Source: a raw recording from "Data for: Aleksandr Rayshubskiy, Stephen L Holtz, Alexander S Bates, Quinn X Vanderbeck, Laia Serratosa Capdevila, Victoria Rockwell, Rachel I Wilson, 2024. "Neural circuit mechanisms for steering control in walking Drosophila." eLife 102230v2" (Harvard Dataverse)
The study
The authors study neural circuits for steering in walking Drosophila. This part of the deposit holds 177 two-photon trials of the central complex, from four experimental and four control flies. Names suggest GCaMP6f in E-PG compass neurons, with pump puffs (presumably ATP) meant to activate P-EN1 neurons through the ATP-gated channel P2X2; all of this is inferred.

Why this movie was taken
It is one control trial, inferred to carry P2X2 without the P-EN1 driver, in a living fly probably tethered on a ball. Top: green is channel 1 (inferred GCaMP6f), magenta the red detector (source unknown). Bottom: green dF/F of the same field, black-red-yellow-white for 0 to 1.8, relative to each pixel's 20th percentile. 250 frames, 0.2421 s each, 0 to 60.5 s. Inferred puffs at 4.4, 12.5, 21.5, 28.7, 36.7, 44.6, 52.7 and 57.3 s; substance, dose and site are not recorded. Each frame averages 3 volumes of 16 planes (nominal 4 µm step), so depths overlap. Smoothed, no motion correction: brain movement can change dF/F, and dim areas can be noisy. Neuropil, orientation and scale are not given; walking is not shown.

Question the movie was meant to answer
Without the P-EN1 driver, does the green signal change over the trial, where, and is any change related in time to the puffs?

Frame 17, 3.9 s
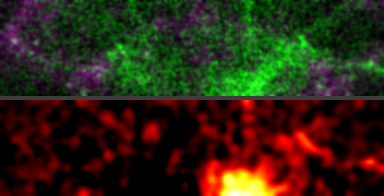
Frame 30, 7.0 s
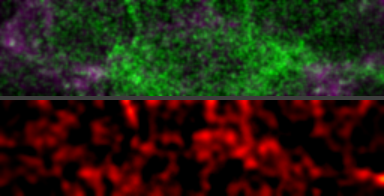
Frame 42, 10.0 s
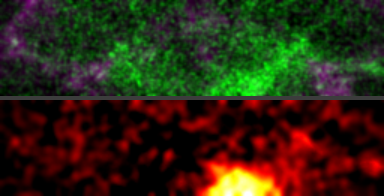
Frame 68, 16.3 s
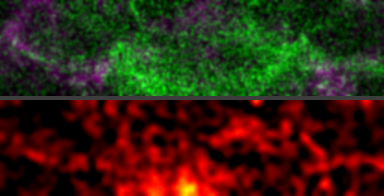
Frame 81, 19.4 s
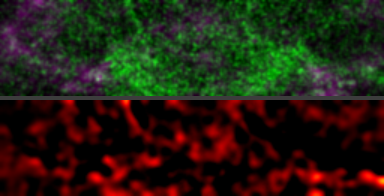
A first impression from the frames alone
One compact neuron group surges about every 5.5 s, out of step with the puffs. Seen: strong compact calcium surges return to nearly the same place about eleven times (near 4, 10, 15, 21, 27, 33, 38, 43, 49, 53 and 59 s), separated by quiet frames such as 6.8, 13.6, 19.4, 31.1 and 41.3 s. Puffs come 4.6 to 9 s apart and do not pace them. Known: a compass bump should follow heading, so it need not revisit one wedge this often. Inference: the fly may make repeated left-right turns around one heading, or the local network may alternate between bursting and recovery, or the bump may persist outside the cropped field and re-enter. The recurrence is the strongest unexplained feature of this control trial.

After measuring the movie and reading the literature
Fly compass activity keeps revisiting one sector
In one control fly, bright activity in the presumed heading compass returned to the same sector 11 times in a minute, with no detected link to the puffs, most likely because the moving heading signal kept passing there, although walking was not available to test this.

The decisive test cannot be run: the fly's turning is not in this movie. One test I could run, for back-and-forth swinging, came out against my earlier reading.

E-PG neurons form a ring in the ellipsoid body where one patch of activity, the bump, represents heading. This fly lacks the driver that would let ATP excite P-EN1 cells, so puffs should hardly move it.

The surges are real: 11 in 60.5 s at one place, mean interval 5.47 s, CV 0.14, without a matching red change or image shift. They are not detectably tied to the eight puffs (p=0.70).

One compact group bursting alone is not supported. Other sectors are timed to the core with different delays: right dorsal 0.97 s later, left lobe 1.45 s later, left dorsal 2.42 s later, each beyond a circular-shift null. This fits a moving bump. Quiet frames do not show where the bump goes: mean ring signal outside the core stays level, but its brightest spot is lower than during surges.

Six of 11 events seemed to enter from the left and leave to the left. A null gives 4.6 (p=0.22), and the left lobe is high on both sides in only 3 of 11. Swinging is therefore not shown. One-way rotation is not shown in trial 11 either (p=0.38); trial 13 of the same fly has a significant direction and repeats the recurrence less evenly, CV 0.27. None of the four movies from flies 02 and 04 shows a clear rhythm, though local autocorrelation reaches 0.40 and 0.65 in two of them.

The regularity remains unexplained. Simulated headings rarely gave it: best was steady turning with little noise, while restoring and oscillating headings gave at most 0.75%. My models are simple, and the trial was picked for its appearance.

Projection and cropping matter: 16 planes overlap, the ring is cut at the bright wedge, and dF/F is per pixel. They could make that wedge look compact and strong, but would not by themselves time the surges.

The source paper reports that control bumps often move spontaneously and can return, and E-PG tracking of turns is established; a model predicts oscillation from over-strong steering. What is new is only the interval regularity in one trial of one fly, which may be ordinary heading tracking. Aligning surges to ball yaw would settle it.

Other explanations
1. Mainly one-way circling, as a form of heading tracking (about 30%). For: low-noise drift was the main simulated case giving low CV; trial 13 rotation index -0.43, p=0.0025, left lobe leads and right dorsal follows the core. Against in trial 11: index 0.18, p=0.38, -0.2 net turns; both left lobe and right dorsal follow the core. Sector phase gave +707 deg, conflicting with the PC phase.
2. Mainly swinging around one heading, as a form of heading tracking (about 20%). For: some single events. Against: reversal nulls p=0.22 and 0.40, oscillating-heading simulations mostly fail.
3. Heading tracking with mixed or unspecified turns (about 25%).
4. Network burst-recovery rhythm independent of turning (about 15%). For: one place strongest, low CV that heading models rarely gave. Against: other sectors follow in sequence, not simultaneously. Needs ball data.
5. Cropping, overlapped planes and per-pixel dF/F making one wedge look special (about 60% as a contributor to strength and apparent compactness; about 5% as cause of timing).
6. Puff response (about 3%): p=0.70. Motion, focus or laser artefact (about 2%): a check.

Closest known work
Nearest, opened: PMC12279373 (source): same preparation, says the bump moves spontaneously in controls and may return. Left as new: only the interval regularity in one trial of one fly.
PMC5440168 (opened in passages): E-PG bump tracks heading as walking flies turn in darkness, with drift. Same: moving local bump. Differs: heading measured; no repeating interval in passages read.
PMC10881397 (opened in passages): model in which over-strong goal steering overshoots and tends to oscillate. Differs: model, not an E-PG recording of such a cycle.
PMC10881393 (opened in passages): E-PG phase follows heading; flies meander or hold a heading. Differs: bar present; no rhythm in passages read.
PMC13641763 (not opened, abstract): ant scanning from central complex steering and oscillators; a lead only.

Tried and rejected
Reversal reading (6 of 11): rejected as evidence, null 4.6, p=0.22; centroid is pulled left when the core is dim. In trial 13 reversals 3 of 12, null 3.2, p=0.73. One-way rotation in trial 11: p=0.38. Puff locking: p=0.70. Motion or red artefact: a check. Random, restoring and oscillating heading models as a source of the low CV: rare or absent. Random refractory intervals: P(CV at or below 0.14) at most 0.002, weakened because the movie was chosen for its look. Searches for a reported E-PG rhythm found no match.

